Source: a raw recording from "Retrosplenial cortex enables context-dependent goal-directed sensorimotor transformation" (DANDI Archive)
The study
Thirsty head-fixed mice learn to lick for water within 1 s of a 3 ms deflection of one whisker, rewarded only in one of two alternating background noises; licking after a 10 ms tone is always rewarded. The authors ask how context changes cortical activity between sensation and movement.

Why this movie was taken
One of many widefield sessions, not chosen for its content. Awake mouse RD057, left dorsal cortex through cleared skull; GCaMP6f in layer 2/3 excitatory neurons (line inferred). One grey panel of dF/F: brighter means more population calcium, but blood volume also alters brightness; no haemodynamic, motion or bleaching correction. Single cells are not resolved. Anterior right, lateral up, midline at bottom; top right corner is outside the brain. Approximate atlas positions (x, y %): whisker S1 (36,42), whisker S2 (34,26), auditory (26,18), tongue/jaw M1 (74,52), whisker M1/M2 (70,81), retrosplenial (43,90). 0-29.85 s, 0.15 s per frame (15 averaged), each pixel's 25th percentile subtracted, black -1.6%, white +4.7%. Pink noise (whisker unrewarded): whisker 2.9 s (lick ~3.2 s, no water) and 9.9 s (no lick response); no-stimulus trial 18.4 s (no lick response); tone 27.5 s (lick ~27.8 s, water). Other movements are unlisted.

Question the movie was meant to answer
Does cortical brightness change around stimuli, licks or at other times, and where?

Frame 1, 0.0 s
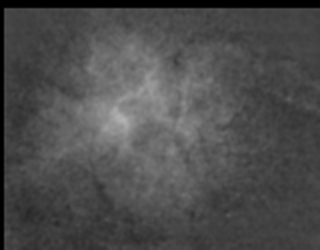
The dorsal cortex of an awake, thirsty mouse links touch and sound to licking, and here layer 2/3 excitatory neurons report their pooled spiking through GCaMP6f, which brightens as calcium enters active cells. A whisker deflection normally travels through brainstem and thalamus to whisker S1, which passes activity to S2 and whisker motor cortex within tens of milliseconds; tongue/jaw motor cortex takes part in licking. Each 0.15 s frame will blur that sequence together. The experiment probes how context gates this route: in the pink noise playing here, a whisker lick earns no water, while a tone lick always does.

Nearly 3 s before the first stimulus, the cortex is not uniformly quiet. Whisker S1 is the brightest area, with weaker elevation spreading toward S2 and into neighbouring somatosensory cortex, while frontal motor and retrosplenial cortex stay near their low baseline. No listed event explains this, so it probably reflects spontaneous activity or unrecorded whisking, which moves the whiskers and drives S1. Thin branching lines through the bright territory look like surface vessels, so blood volume may contribute to the pattern, and a single frame cannot separate it from calcium.

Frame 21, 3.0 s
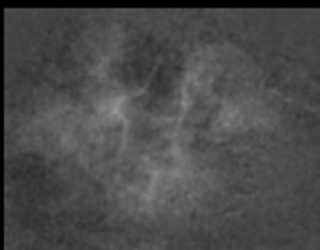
Spontaneous activity moves across the cortex before any stimulus arrives. Whisker S1 and S2 fade from their early peak by 0.9-1.1 s, while somatosensory cortex anterior to them brightens sharply, then subsides by 1.5 s. Whisker S1 and S2 flicker back once at 1.2 s, as a medial parietal patch appears. The anterior territory probably represents the face or mouth, so an unlisted facial movement is a plausible cause. Patches that come and go within a few tenths of a second fit GCaMP6f calcium better than blood volume.

Dimming follows in the same places: whisker S1/S2 from 1.5 to 2.2 s, then the anterior territory at 2.5 s. Such a lag is what increased blood flow after activity would produce as haemoglobin absorbs light, though reduced firing could also contribute.

At 3.0 s, in the first frame after the whisker deflection, whisker S1 jumps by 1.2% and becomes the brightest cortex, from a level that had been sinking slowly since 2.4 s. S2 and the tongue/jaw S1 and M1 territory rise with it by 0.6-0.9%. Touch probably contributes, since a whisker deflection evokes focal activity in S1 and S2 in similar mice [PMC8285666]. A jump of the same size came at 1.2 s without a stimulus, so one trial cannot prove it. Whisker motor cortex rises only slightly.

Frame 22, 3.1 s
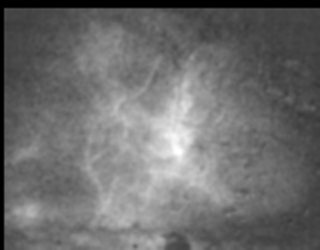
A broad wave of activity takes hold of the dorsal cortex within one 0.15 s frame, around the unrewarded lick at about 3.2 s. The strongest brightening is not in whisker S1 or tongue/jaw M1 but between them, in somatosensory cortex that probably represents the limbs, which gains about 3%. A weaker band reaches laterally into the face or mouth area. The mouse is therefore probably moving its body as well as its tongue, although planned movement and returning sensation cannot be separated here.

Whisker S1 and the auditory region rise by about 0.9%, and tongue/jaw M1 only modestly. Calcium probably dominates in limb cortex, because in GFP control mice from this dataset the same territory never gains more than about 1% in one frame.

Retrosplenial cortex, whisker M1/M2 and a posterior medial patch also jump, by 1.5-2.5%. These need more caution: in one GFP control mouse, whose fluorescence does not report calcium, they jump by 1.3-2.8% in one frame around a lick. Midline blood, movement or stray light may therefore supply much of the medial rise here, although touch signals or whisking could also recruit whisker M1/M2.

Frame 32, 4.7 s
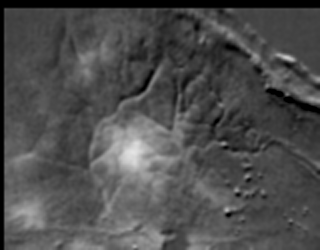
The lick-related wave loses about half its strength within half a second, then activity regroups more posteriorly. The limb territory, brightest at 3.3 s, dims through 3.6 s, as do whisker S1 and the medial arm toward whisker M1/M2, and tongue/jaw M1 reaches baseline by 3.9 s. With no water delivered, the mouse has nothing to consume, which may help explain the short motor episode, but unlisted licks cannot be excluded.

From 3.8 s a compact focus appears posteromedial to the earlier peak and medial to whisker S1. The cortex there had fallen to 1.7% at 3.6 s and climbs to 3.6% by 4.7 s, so this is new activity rather than slow calcium decay. It is probably trunk or hindlimb somatosensory cortex, or adjoining parietal cortex, so a body or posture shift is a good guess. Limb cortex also rebounds briefly at 4.1-4.2 s. A spot between auditory cortex and S2 recovers.

Paired bright and dark edges on vessels and along the window margin appear from 3.8 s and strengthen at 4.2 s, so the head or preparation has shifted. The broad focus is probably calcium. Frontal dimming could be motion or increased blood volume, and the posterior medial patch and whisker M1/M2 brighten again while the edges are strong, so movement or blood may drive them.

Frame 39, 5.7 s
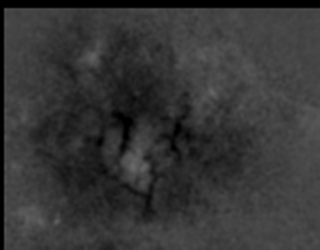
The trunk/hindlimb or parietal focus stays active until about 5.6 s, then falls sharply by 5.7 s, leaving a weak remnant. This ends nearly 2 s of sustained firing, much longer than the lick wave, and suits a held posture or body movement better than one brief twitch. The brain settles back between 5.0 and 5.4 s, when the paired vessel edges vanish. The focus survives that return, so motion did not create it, whereas the dim anterolateral frontal cortex recovers with it, so motion probably explains much of that dimming.

Blood now probably shapes the signal strongly. From 5.4 s surface vessels around the focus become solid dark branches, and a broad dim zone spreads through whisker S1/S2 and toward tongue/jaw M1. About 2.5 s after the lick wave, this fits activity-driven vessel dilation, with more haemoglobin absorbing light. It may exaggerate the focus's fall and hide activity nearby. The posterior medial patch fades too, while the spot between auditory cortex and S2 persists weakly.

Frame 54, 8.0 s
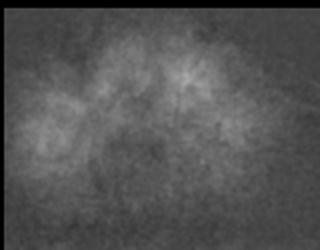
Blood probably dominates first: from 5.7 to 6.0 s the dimming deepens through the trunk/limb territory and whisker S1, blackest around the vessels beside the former focus. Firing in the focus probably stopped, removing the calcium signal that had masked haemoglobin absorption, because its loss of nearly 2% within one frame is faster than any fall seen there in GFP control mice from this dataset. The surrounding dimming is no faster than blood alone produces in those mice, though suppressed firing could add to it. The zone then clears from anterolateral to posterior, and a vessel segment by the focus stays dark until 7.2 s.

Renewed activity probably follows behind this clearing, although the vessels' own recovery is hard to exclude. The cortex between whisker S1 and the mouth or face area brightens by 7.2 s, and a posterior patch, perhaps visual cortex, climbs steadily from its darkest at 6.8 s to a peak at 8.0 s. By 8.0 s an arc links this patch with the whisker S1/S2 border, mouth or face cortex and tongue/jaw M1, while the trunk/limb territory and medial cortex stay lower. The arc's separate patches suggest calcium more than its speed does. No stimulus is listed, so unlisted orofacial movement or arousal is a fair guess.

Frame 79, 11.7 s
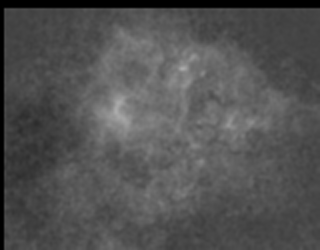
The cortex keeps switching areas on and off, with no sign of a strong wave locked to the whisker. The mouth/face part of the arc collapses by 8.6 s while part of limb cortex stays raised, then mouth/face cortex flares again from 8.9 to 9.2 s. Such reversals probably reflect orofacial or body movements, with calcium leading.

A small patch lateral to whisker S2 lights up at 9.8 s, before the second whisker deflection, and is already fading at 9.9 s. A broad, modest rise then follows the deflection, peaking in limb cortex at 2.0% at 10.2 s and taking in mouth/face cortex, with smaller rises in frontal and medial cortex. Whisker S1 gains only about half a percent per frame to 0.9% at 10.1 s, without a focus of its own, and its recovery began before the deflection. A weak touch response is possible, but movement or arousal fits the limb peak better. Mouth/face cortex stays raised to 10.7 s although the mouse does not lick, so activity of this size alone does not produce a lick.

Whisker S1 becomes a compact focus only at 11.7 s, about 1.8 s after the deflection, which suits whisking or spontaneous firing better than the touch itself. The visual patch is now dark, probably from delayed blood inflow or reduced firing, while bright vessel-like lines and spots nearer the front suggest vascular change or motion.

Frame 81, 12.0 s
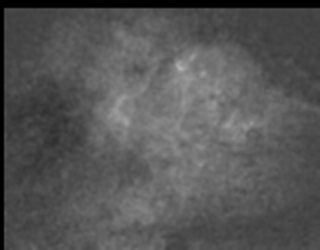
Whisker S1 holds most of its activity: its brightness eases only from 2.0% at 11.7 s to 1.7% at 12.0 s, and the compact focus spreads and softens. A thin curved line crosses the glow and reaches toward the S2 border. This looks like a surface vessel, brighter than its own baseline perhaps because it holds less blood or has shifted slightly. The compact focus at 11.7 s therefore probably included some vessel signal as well as whisker S1 firing.

Elsewhere activity becomes more even rather than moving as a wave. Limb cortex and the cortex bordering tongue/jaw M1 fill in modestly, continuing a slow climb of tongue/jaw M1 that began about a second earlier, and a faint patch grows near the posterior midline, perhaps parietal or retrosplenial cortex. This may reflect mild arousal or small movements, or partial clearing of blood. The visual territory stays dim, from delayed blood inflow or reduced firing. No stimulus or lick is listed here.

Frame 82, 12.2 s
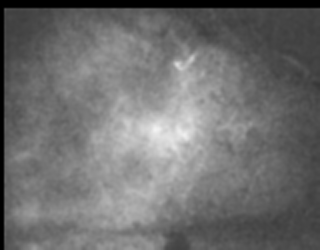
Limb somatosensory cortex leads a new wide burst of activity within one 0.15 s frame, although no stimulus or lick is listed. The brightest cortex lies anteromedial to whisker S1, close to the peak seen around the lick at 3.1 s, so the mouse is probably moving its body. That resemblance suggests much of the earlier wave also reflected movement rather than touch alone.

Probable trunk/hindlimb cortex and mouth/face cortex join in the same frame, gaining 1.7% and 1.2%, while tongue/jaw M1 and whisker M1/M2 change much less. Limb cortex gains 2.3%, more than twice the fastest one-frame rise seen there in GFP control mice from this dataset, so calcium probably dominates. The dim visual territory fills in by 1.4%, also faster than in those mice, so new calcium probably overrides the haemoglobin absorption, perhaps with arousal adding a widespread component.

The midline and a posterior medial patch brighten too, but in a GFP control mouse they can jump as much without calcium, so movement or blood may explain that part. The window margin shows little displacement in this frame, so motion is a poor explanation for the broad limb focus.

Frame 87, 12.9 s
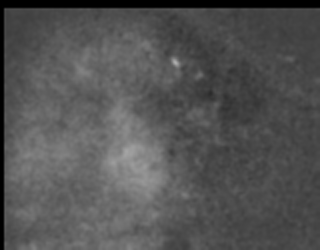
Limb somatosensory cortex peaks at 12.3 s, then activity contracts toward its posteromedial part. Probable trunk/hindlimb or adjoining parietal cortex had risen in the same frame as limb cortex and simply holds about 2.5% until 12.8 s, while limb cortex falls from 3.0% at 12.6 s to 1.3% at 12.8 s. A posteromedial focus is therefore left at 12.9 s, with a faint arm toward whisker S1. Nothing visibly travels: the posterior cortex outlasts the limb cortex, through longer firing, slower calcium decay or later blood inflow. The lick wave left a focus in the same place at 3.9 s, but there the trunk cortex brightened anew. A body movement or posture adjustment remains a good guess for both, and neither whisker touch nor a listed lick is needed.

Anterior cortex falls first and furthest. Whisker M1/M2 returns near baseline, while mouth/face cortex and the border of tongue/jaw M1 turn dim. Incoming blood probably deepens this loss as firing drops. Vessel edges at the frontal margin from 12.5 to 12.8 s show movement, but they fade by 12.9 s while the dim zone remains, so motion alone explains it poorly.

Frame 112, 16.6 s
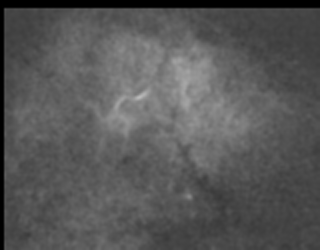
Blood probably takes over first, following the last burst. By 13.5 s, a little over a second after limb cortex peaked, a deep dim zone with dark branches covers limb and neighbouring mouth/face cortex. The former trunk/hindlimb focus dims less and clears later, so the darkest part lies there by 14.1 s, and by 14.7 s the zone has largely cleared. Blood inflow trailing the neurons that fired would produce this, although reduced firing could deepen it.

Whisker S1 brightens beside the clearing zone, forming a small focus of about 1.3% at 14.3-14.6 s, with a brief spot near auditory cortex at 14.3 s. It fades to 0.3% by 15.6 s. It then returns within 0.3 s at 15.9 s, and by 16.1 s an arc joins it to mouth/face cortex, much like the pattern at 8.0 s. Activity reaches tongue/jaw M1 by 16.6 s, suggesting whisking or orofacial movement, with no stimulus or lick listed. Trunk/limb cortex dims again at 16.1 s after only a faint rise at 15.2 s, so reduced firing is plausible there. The sharp curved line at the whisker S1/S2 border is probably the vessel seen earlier, not a neural focus.

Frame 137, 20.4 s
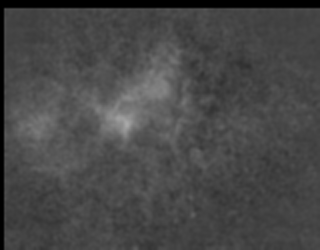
Activity spreads backward through the cortex, declines, then gathers again in whisker S1. Whisker S1/S2, limb and mouth/face cortex peak together near 17.0 s, with whisker S1 at 2.3%. Mouth/face and limb cortex fade next, while probable visual cortex keeps rising to 17.6 s and, with whisker S1/S2, outlasts the front at 17.9 s. By 18.6 s nearly everything is low except for weak patches in whisker S1 and near the posterior edge. The front-to-back fading fits blood inflow trailing activity, with falling firing probably adding to it.

The no-stimulus trial at 18.4 s falls within this decline. Yet whisker S1 and S2 then brighten together, from 0.3% and 0.2% at 18.6 s to 1.2% and 0.9% at 18.9 s, and form a clear focus about half a second after a deflection that never came. Tongue/jaw M1 also recovers by 19.2 s. Spontaneous activity, probably with whisking, can therefore mimic a touch response in both size and place. Whisker S1 fluctuates between about 0.7% and 1.4% from then on, and at 20.4 s a band joins it to mouth/face cortex, with a visual patch behind. Its diffuse glow grows while the curved vessel line weakens, which favours calcium.

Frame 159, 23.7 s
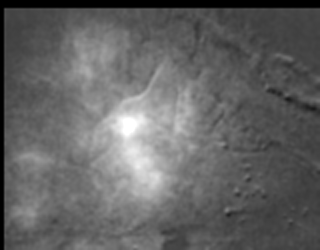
Trunk, limb and whisker S1 cortex join in a strong burst after a quiet interval. First the earlier sequence repeats: lateral mouth/face cortex and the frontal cortex around tongue/jaw M1 go dim by 20.6-21.5 s, while whisker S1 stays active and fades only by 22.1 s. Blood inflow trailing activity probably contributes, with reduced firing. Limb and mouth/face cortex rise modestly at 22.6 s and weaken by 23.1 s.

The burst starts at 23.4 s, when limb and probable trunk/hindlimb cortex jump within one frame. At 23.6 s trunk/hindlimb cortex is brightest, at 3.8%, with an arm reaching toward whisker S1. By 23.7 s the anteromedial edge of whisker S1 has overtaken it and nearly saturates the display. Activity thus seems to begin in body cortex and then build at the whisker border, as a body movement joined by whisking would predict. The auditory region also brightens, but whisker M1/M2 and tongue/jaw M1 rise little. No stimulus or lick is listed; self-made sound or arousal could explain the auditory part. The posterior medial patch brightens too, though movement or blood could cause that.

Paired edges on frontal vessels from 23.4 s and the sharper curved vessel show brain motion, which fits movement but cannot easily create such broad, smooth foci.

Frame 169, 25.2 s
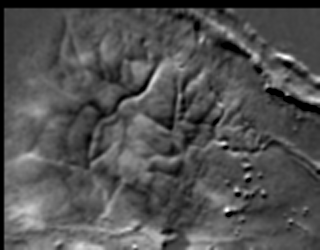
Limb and trunk somatosensory cortex carry the burst through two peaks. The separate foci join by 24.0 s and reach their widest at 24.2 s, extending anteriorly toward mouth/face cortex. The spread probably follows sensory input from a growing body movement, with local cortical connections helping. Frontal vessel edges stay weak through this peak, so calcium explains it better than motion.

Activity contracts at 24.4-24.6 s, then surges again at 24.8 s, when the cortex as a whole is brightest. Limb cortex returns to 4.5%, whisker S1 reaches 3.1%, and mouth/face cortex and tongue/jaw M1 also rise to 2.8% and 1.9%, so the second surge recruits more orofacial cortex than the first. Whisker M1/M2 remains near 1%. Paired edges strengthen at 24.8 s and become strong at 24.9 s as the brain shifts further, so vigorous movement probably accompanies this surge, although no lick or stimulus is listed.

The focus then collapses by 25.2 s, within half a second of the second peak, while the posterior medial patch brightens. Firing probably fell as arriving blood absorbed more light; displacement makes the fine dark vessels unreliable evidence of dilation, and the patch may itself reflect displacement or blood.

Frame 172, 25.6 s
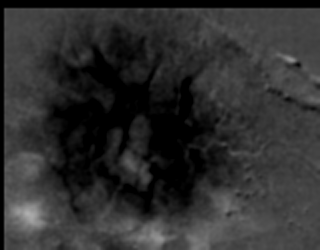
Blood inflow probably now dominates the cortex that was most active. Within 0.45 s, dimming grows from the surface vessels into the tissue between them, until much of limb/trunk, whisker S1/S2 and mouth/face cortex falls to the display floor. It is deepest about 0.9 s after the burst's last peak, in much the same territory, as expected if firing neurons made nearby arteries dilate and extra haemoglobin absorbed light. In other widefield work an activity-independent marker darkens about 1 s after a visual stimulus [PMC8285666]. The drop resembles that at 5.7-6.0 s but covers about twice the area, after a stronger burst. Lost calcium, as firing ended, probably adds to it.

Paired vessel edges fade as the brain settles back, yet the dark branches become solid and wider, so dilation is now better supported than at 25.2 s. A trunk/hindlimb remnant stays brighter between vessels, probably residual calcium or less blood. The midline and whisker M1/M2 flare at 25.4-25.5 s, while displacement is still large, and drop sharply by 25.6 s. The posterior medial patch stays bright. A GFP control mouse shows the same medial patch beside darkened cortex, so these bright spots need not be neurons.

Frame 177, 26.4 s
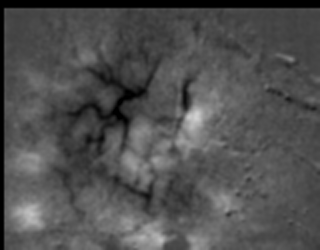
Tissue between the surface vessels recovers first, probably as extra blood leaves the capillary bed and some firing resumes. From 25.8 s the dimming lifts from anterolateral mouth/face cortex backward into limb/trunk cortex, while the large vessels narrow but stay dark. They may be still-dilated arteries or veins draining later, and the movie cannot tell which. Whisker S1, crossed by these branches, lags behind.

New activity probably emerges from 26.3 s. The trunk/hindlimb remnant and limb cortex each gain more than 1% in one frame, and a compact focus rises at the limb-mouth/face border by 26.4 s. This is slightly faster than blood clearance produces there in GFP control mice from this dataset, so calcium is likely but not certain. Frontal vessel edges, nearly gone by 25.8 s, return at 26.3-26.4 s, which suggests renewed movement, probably of a limb or the face, though displacement beside a dark vessel may sharpen the focus. The posterior medial patch, midline and whisker M1/M2 rebound with those edges, so motion or blood may drive them. No stimulus or lick is listed, and the tone is still about a second away.

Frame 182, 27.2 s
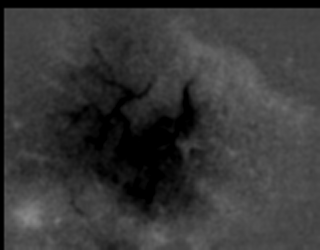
Limb and trunk cortex lose their renewed activity, and blood probably takes over again just before the tone. The limb-mouth/face focus weakens from 26.6 s and is nearly gone by 26.9 s. It outlasts the frontal vessel edges, which vanish by 26.7 s, so displacement alone did not create it. Dimming then spreads from the vessels into limb cortex and the trunk/hindlimb remnant by 26.9 s and engulfs both by 27.0-27.2 s, while whisker S1 darkens further.

No burst as large as that at 24.2 s precedes this. The blood from that burst may never have left, since the vessels never cleared, and renewed calcium may merely have masked it. Fresh dilation after the brief activity at 26.4 s or suppressed firing could add to the loss.

The posterior medial patch persists more weakly, and a faint band remains along the anterolateral margin, perhaps orofacial cortex or an edge effect. The tone will therefore reach a cortex whose baseline is far from flat.

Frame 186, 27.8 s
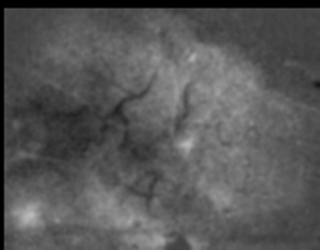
Licking now recruits a broad stretch of somatosensory, orofacial and frontal cortex. At 27.8 s, around the rewarded lick, brightness jumps within one frame across mouth/face cortex, tongue/jaw M1, limb cortex and frontal cortex out to whisker M1/M2. Limb cortex gains most, 1.8%, but it starts from below baseline because blood still darkens it, so its lower brightness does not mean that it responds less. Calcium probably drives the somatosensory and tongue/jaw rise, but lick planning, movement and returning mouth sensation fall within the same frame. The midline and posterior medial patch also jump, as at the first lick, and a GFP control mouse shows that this medial part can occur without calcium.

Blood was already receding: dimming over limb/trunk cortex eases from 27.3 to 27.6 s, starting before the tone, and narrowed vessels stay dark at 27.8 s. The auditory region climbs from 27.5 s, with the tone, but only as part of a broad rise around it, so no separate tone response can be claimed. Whisker S1 and cortex behind it remain relatively dim. A compact bright spot at the border of limb cortex and tongue/jaw M1 was already visible as a small forked shape in the dark tissue from 26.9 s, so it is probably largely vascular.

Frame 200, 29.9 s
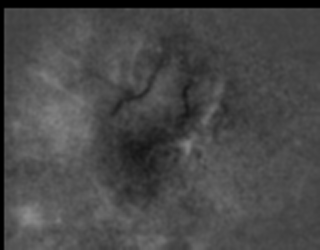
Rewarded licking drives orofacial cortex harder, then activity sweeps backward and blood probably follows. From 27.9 to 28.1 s, within about 0.3 s of the lick, mouth/face cortex peaks near 3.7% at the tongue/jaw S1 position, having gained more than 2% in one frame. Tongue/jaw M1 reaches 2.3%, limb cortex 3.3% and frontal cortex less. Unlike the lick at 3.1 s, tongue/jaw cortex now outshines limb cortex. By 28.5 s the front has faded and limb and trunk/hindlimb cortex are left. Trunk/hindlimb cortex doubles from 1.0% to 2.4% while limb cortex is already falling, so it is recruited later rather than decaying more slowly, although easing blood absorption could add to the rise. Licking and drinking may pass into a body adjustment. By 28.8 s a small trunk/hindlimb focus and the brighter posterior medial patch remain.

Dimming with dark vessels covers mouth/face cortex by 28.8-29.1 s, about a second after its peak, and centers on limb/trunk cortex by 29.6 s, while the front recovers by 29.9 s. That order fits blood inflow trailing firing, so it could hide continued drinking activity. Cortex behind whisker S1, perhaps visual, stays modestly raised.

Brightness therefore rose around both listed licks, but also changed strongly without any listed event.

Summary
Layer 2/3 neurons in the dorsal cortex exchange touch, movement and internal-state signals, and GCaMP6f reports their pooled activity. Active tissue also draws in blood, which absorbs light, so brightness mixes both. Whisker S1 was already active at 0.0 s and stepped up by 1.2% just after the first deflection (3.0 s). Around the unrewarded lick (3.1 s), activity rose within one frame, led by limb somatosensory cortex, then regrouped in trunk/hindlimb or parietal cortex until 5.6 s. The second deflection (9.9 s) was followed by a modest, limb-centred rise at 10.1-10.4 s, with no distinct S1 focus. Arcs joining whisker S1 to mouth/face cortex formed without listed events (8.0, 16.1 s), as did limb/trunk bursts (12.2 and 23.4-24.9 s), probably with body movement. Deep dimming with dark vessels followed the larger bursts (5.7-6.0, 13.5-14.1, 25.3-25.6 s), probably from blood inflow plus falling firing. Around the rewarded lick, limb and mouth/face cortex rose together at 27.8 s, tongue/jaw S1 peaked at 28.1 s, trunk/hindlimb cortex followed by 28.5 s, and dimming came next.

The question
The movie answers this partly. Brightness clearly changes around both listed licks: mainly in limb cortex at 3.1 s, and in tongue/jaw S1, limb cortex and tongue/jaw M1 at 27.8-28.1 s. It also changes at other times, with the strongest burst, in limb/trunk cortex and whisker S1 (peaks 24.2 and 24.8 s), matching no listed event. Stimulus responses stay uncertain. A step centred on whisker S1, with S2, at 3.0 s probably includes touch, but S1 and S2 also brightened by about 0.8% around 18.9 s, half a second after the no-stimulus trial began, and 9.9 s shows little. Auditory cortex rises around the tone only within a broader rise. One session in one noise context, uncorrected for blood and motion, cannot show context effects or separate sensation from movement. Control mice expressing GFP, whose fluorescence ignores calcium, show slow changes of similar size and abrupt midline jumps at a lick, so the fast limb and tongue/jaw rises are the safest neural signals here.

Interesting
1. After both listed licks, trunk/hindlimb or parietal cortex brightened anew as limb cortex faded (3.6-4.7 and 28.1-28.5 s). After the 12.2 s burst it only outlasted limb cortex, having risen with it. A posture adjustment after licking could explain the late rise, which slow calcium decay cannot, though easing blood absorption might add to it. Confidence is moderate for the pattern and low for the cause. Filming the body and mapping limb and trunk responses would test this.

2. Dimming was deepest about 0.9-1.2 s after activity peaked at 12.3, 24.8 and 28.1 s, and later after the first lick, where the trunk focus lasted longer. It covered much the same territory and was most extensive after the strongest burst (25.6 s). This suggests neurovascular coupling strong enough to look like neural suppression. Confidence is fairly high, because GFP control mice also show deep dimming with dark branching vessels, though firing may also fall. Interleaved 405 nm or reflectance imaging would separate the two.

3. The posterior medial patch stayed bright while limb/trunk cortex went dark (25.2-25.6 s) and jumped around both licks. It might be medial visual or retrosplenial cortex carrying an arousal or movement signal, but one GFP control mouse shows a patch in the same place that jumps by 2.8% around a lick. Midline blood, displacement or stray light is therefore the better guess. Confidence that it is neural is low. Blood-corrected imaging with pupil and face video, and a light-leak test, would help.

